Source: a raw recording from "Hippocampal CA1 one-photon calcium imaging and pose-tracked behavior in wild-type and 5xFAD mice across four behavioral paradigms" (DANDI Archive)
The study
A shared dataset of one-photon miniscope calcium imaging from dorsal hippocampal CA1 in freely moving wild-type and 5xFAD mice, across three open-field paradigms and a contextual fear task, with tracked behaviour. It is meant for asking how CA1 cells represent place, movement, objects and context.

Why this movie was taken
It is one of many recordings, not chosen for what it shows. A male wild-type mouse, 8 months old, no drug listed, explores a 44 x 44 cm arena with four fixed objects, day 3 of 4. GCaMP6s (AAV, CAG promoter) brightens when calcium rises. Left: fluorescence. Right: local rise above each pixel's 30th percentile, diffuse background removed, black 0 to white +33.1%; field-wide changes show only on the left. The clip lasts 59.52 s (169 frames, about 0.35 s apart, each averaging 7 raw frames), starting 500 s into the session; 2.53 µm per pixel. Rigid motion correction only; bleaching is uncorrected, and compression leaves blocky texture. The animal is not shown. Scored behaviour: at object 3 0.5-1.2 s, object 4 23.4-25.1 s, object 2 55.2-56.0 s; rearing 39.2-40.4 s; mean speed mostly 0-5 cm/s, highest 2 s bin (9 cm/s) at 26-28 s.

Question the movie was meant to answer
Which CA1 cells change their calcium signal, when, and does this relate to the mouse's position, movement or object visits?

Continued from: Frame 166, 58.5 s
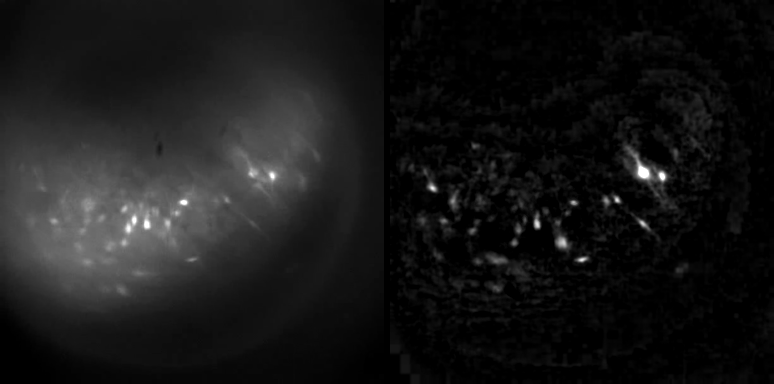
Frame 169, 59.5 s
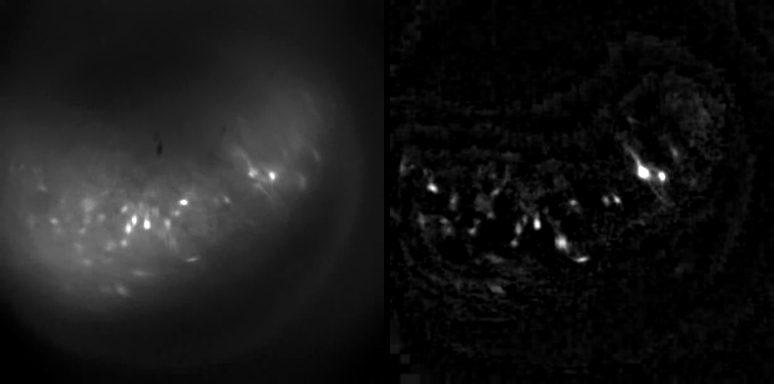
The far-end CA1 neuron's burst peaks near 58.8 s and starts to decay by the end of the clip. Its soma still clips at the top of the display range, but in raw fluorescence it has lost about a fifth of its rise by 59.5 s, while its thin processes have lost about a quarter to a third, the same dendrite-ahead-of-soma order seen after earlier bursts. The adjacent soma stays bright throughout.

The spindle cell and its thin processes fall steadily after 58.1 s, losing about a third to a half of the remaining signal in each frame and nearly fading by 59.5 s. The soma below the cluster decayed at a similar rate after its 55.3 s burst, so ordinary clearance after firing stops explains this without a focus shift.

The soma below the cluster that rose at 58.1 s stays raised with a faint process, and the diffuse patch nearby fades, as does the near-end cell's short process.

No object visit or rear is scored. Across the clip CA1 turns over cell by cell, and single visits with only coarse zone scoring cannot assign place or object coding.

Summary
CA1 pyramidal neurons combine CA3 and entorhinal input under interneuron control; firing admits calcium, which GCaMP6s reports with a slow decay. Over 59.5 s, a small, changing subset was active while most cells stayed near their low level. Activity began in the central cluster and one strong far-end cell (0 s), then moved through gap cells to an intense, two-part far-end burst (13.5–17.0 s) and back to the gap (17.7–21.6 s). Cluster-edge and near-end cells fired around the object 4 visit. Gap cells and far-end processes rose nearly together at 28.7–29.1 s, a lull followed to 32.6 s, and separated cells then fired at 32.9–33.7 s. Some cells switched on just before the rear (38.6 s) and others along the band during it (40.0–40.4 s); one gap cell dominated at 42.9 s. The cluster rose broadly at 53.9–54.2 s and surged at 55.6 s. A far-end burst at 58.5 s was starting to decay at the end. Many bursts filled probable dendrites. Slow decay makes successive bursts overlap, so this turnover need not be a travelling wave.

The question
Partly. The movie shows which cells change and when; it does not establish what drives them. The best candidate for position is one lower-cluster cell, which averaged about 26% above its low level in both stays in the centre zone (0–2.0 and 54.3–57.5 s), against about 4% elsewhere and 6% in the fastest bin. Much of the active set at the start also returned at 54–58 s. Both stays included an object visit and faster movement than most of the clip, so place, object and movement are confounded. Raw background followed speed across 2 s bins (r about 0.7, and 0.4–0.6 in two other wild-type mice), so broad brightening at 26.6 and 54–57 s is partly diffuse signal or motion. Object 4 cells rose up to 0.7 s before the visit was scored (23.4 s). Two cells firing at 55.3 s near object 2 also fired at 10.6 and 35.1 s without a visit, so they are not specific to it. Rear-related brightening occurred once. Cell traces aligned with full tracking across the session are needed.

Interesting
1. Processes often dim before their somata. At 34.4 s a gap cell's long process was near baseline while its soma kept 70% of its peak; cells at 24.4 and 31.2 s showed the same order after scaling each part to its own peak. Thin dendrites may clear calcium faster through their high surface-to-volume ratio, or dendritic invasion may end before somatic firing. I am fairly sure of the order but unsure of the cause, as process signals are weak. Test: two-photon imaging with somatic recording.

2. Separated sites sometimes rise within one frame: 29.1 s (mouse nearly still), 40.4 s (rearing) and 55.6 s (object 2, centre). Shared input could do this; a sharp-wave ripple suits the first best, though CA1 cells also synchronise outside ripples [PMC12517686]. My confidence is low: frames blur timing and chance overlap is possible. Test: record field potentials, and compare coactivity with time-shuffled traces.

3. An elongated profile below the cluster starts to rise at about 39 s, as the rear begins, climbs until about 53 s and is still raised at 59.5 s, while neighbours turn over. It could be a tonically active interneuron, a glial cell, or a neuron with persistently high calcium. The persistence is certain; identity is not. Test: follow it all session, then label interneurons, glia and damaged cells.

